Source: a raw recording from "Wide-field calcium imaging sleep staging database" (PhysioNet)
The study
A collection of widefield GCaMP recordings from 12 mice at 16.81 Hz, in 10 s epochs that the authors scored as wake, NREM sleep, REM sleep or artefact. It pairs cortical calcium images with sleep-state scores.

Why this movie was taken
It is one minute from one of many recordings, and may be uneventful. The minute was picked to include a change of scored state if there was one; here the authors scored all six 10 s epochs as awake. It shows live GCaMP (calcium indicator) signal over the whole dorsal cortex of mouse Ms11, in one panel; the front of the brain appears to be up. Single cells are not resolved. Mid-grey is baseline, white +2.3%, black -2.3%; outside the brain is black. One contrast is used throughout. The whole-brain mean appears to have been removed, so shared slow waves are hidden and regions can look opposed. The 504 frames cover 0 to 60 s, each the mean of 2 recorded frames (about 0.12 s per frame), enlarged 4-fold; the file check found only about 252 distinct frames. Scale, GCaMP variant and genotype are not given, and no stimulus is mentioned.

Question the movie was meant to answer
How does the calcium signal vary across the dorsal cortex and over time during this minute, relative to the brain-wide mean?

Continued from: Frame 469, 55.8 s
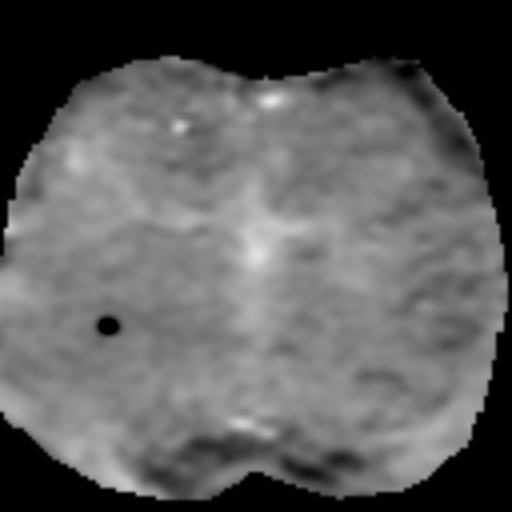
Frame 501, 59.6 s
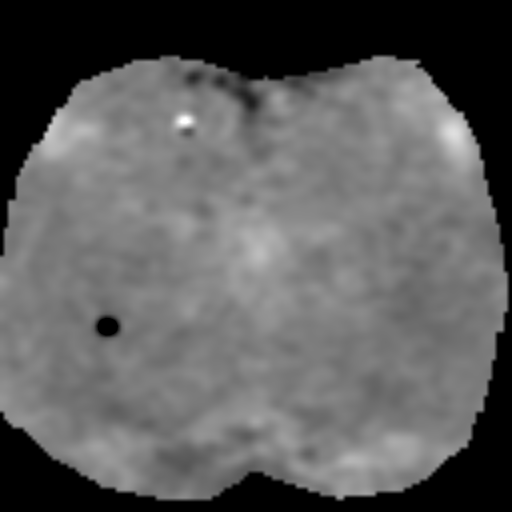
Probable orofacial sensorimotor cortex brightens at matching anterolateral places in both hemispheres at 59.5 to 59.6 s, the most balanced such pair since 0.8 s. It follows dimming of one margin from 57.1 to 58.3 s, which largely lifts by 59.0 s. The symmetry favours brief bilateral firing, perhaps with face movement. However, both patches touch the edge, and the frontal midline darkens while the posterior margin dims on one side, so movement remains possible.

Before this, the brain and veins recover from the third disturbance. The midline arms and lateral vessel streaks are gone by 56.4 s, and the posterior darkness gives way by 57.1 s to a stable, vessel-like arch. This supports displacement followed by return. Central somatosensory cortex stays raised as a compact patch in one hemisphere until about 57.4 s, then fades to the mean by 59.2 s. With no partner left opposite, a repeated post-movement response remains unproven.

The midline then brightens again from 57.7 s and persists, at about 0.5% by 59.2 s. Its profile still peaks on the probable sagittal sinus and carries faint arms, as during the disturbances, so falling blood absorption or a small displacement is as likely as medial motor or hindlimb firing.

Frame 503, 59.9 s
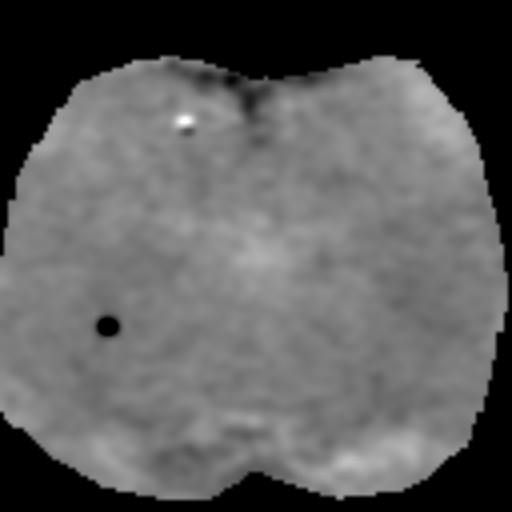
The paired activity in probable orofacial sensorimotor cortex begins to subside. Both anterolateral patches weaken by 59.8 s and have lost a little under half of their height by 59.9 s, leaving a thin raised edge in one hemisphere and a broader, diffuse rise in the other. The shared timing fits a brief bilateral burst, perhaps with a face movement, and a fall of this size in about a quarter of a second is possible for a fast GCaMP. However, the frontal midline's dark, vein-like line changes shape over the same steps, so a small brain shift explains it equally well.

Medial cortex stays weakly raised, sharpening slightly at 59.8 s with faint extensions along the midline and sideways, then fading to a more diffuse patch. That is the sinus-and-arm pattern of the earlier disturbances at low strength, so blood or displacement probably contributes much of it. The posterior arch persists, and most other cortex remains near the brain-wide mean.

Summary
In this awake mouse, GCaMP pools calcium from local neuronal populations, while blood absorption and tissue movement can also change the light. Through most of the first 39 s, cortical areas stayed near the brain-wide mean (0.0, 24.3 s), broken by short jumps of the posterior venous margin near 0 to 1, 4, 16, 20, 28 to 29 and 32 s. Probable orofacial cortex brightened briefly at 1.9, 11.5, 16.2, 20.4, 25.3 and 29.6 s, usually with a weaker partner opposite, and central, probably somatosensory, cortex rose or fell weakly on both sides. A midline rise at 0.6 to 0.8 s peaked on the probable sagittal sinus and soon reversed.

From about 40.0 s, the posterior margin and the midline reversed repeatedly within fractions of a second (41.0 s). Brain displacement or venous pressure changes explain this better than firing. Central cortex was raised on both sides during this, peaked at 42.6 s and faded by about 46 s, the most neuron-like response of the minute. Similar disturbances returned at about 53.0 and 54.9 s, with a weaker central rise. Most cortex was again near the mean by 59.9 s, with the midline weakly raised.

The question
The movie answers this partly. Relative to the brain-wide mean, most of the cortex varies by only a few tenths of a percent, and the largest departures lie along the midline and posterior and anterolateral margins (41.0, 53.0 s), where blood and movement probably dominate. The clearest regional calcium candidate is the mirrored central rise at 42.0 to 46 s; the repeated orofacial pairs (20.4, 29.6, 59.6 s) are less secure. The medial rises share one sinus-centred pattern and are weak evidence of firing. Absolute activity and any shared wave cannot be recovered after mean subtraction, so a raised area may have gained activity or its surroundings lost it. With all epochs scored awake, the movie shows no sleep transition. Neither behaviour nor a blood signal is available to separate the causes.

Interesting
1. Central cortex on both sides peaked about two and a half seconds after the disturbance that began near 40 s, and rose more weakly after the one at 53.0 s. A similar rise near 4.0 s was followed by a dip about two seconds later. This could be sensory feedback or motor activity linked to body movement, with blood volume rising afterwards. Confidence is moderate for the response near 42 s, low for repetition. Body video, a blood-corrected signal and averaging over many movements would test it.

2. The posterior veins and sagittal sinus changed in opposite directions at 40 and 53 s, with nearly the same spatial pattern. In another recording of this mouse, posterior jumps were almost absent during 30 s scored as REM sleep and began a few seconds into scored waking, as expected if body movement drives them. Movement might squeeze veins and shift the brain; in other mice most dural vessels narrow during running [PMC4181491]. Confidence is fairly high that this is not mainly neural, low for the exact cause. Abdominal muscle recording, reflectance imaging and motion tracking would test it.

3. Probable orofacial cortex brightened at 11.5, 16.2, 20.4, 25.3 and 29.6 s, four to five seconds apart, often with a partner opposite and a jump of the posterior margin. This could reflect recurring face or body movements; in other mice, chewing and licking also move the brain itself [PMC12119086]. Confidence is moderate that movement is involved, low that the patches are mainly firing. Face video, pupil recordings and an activity-independent fluorescent control would test it.

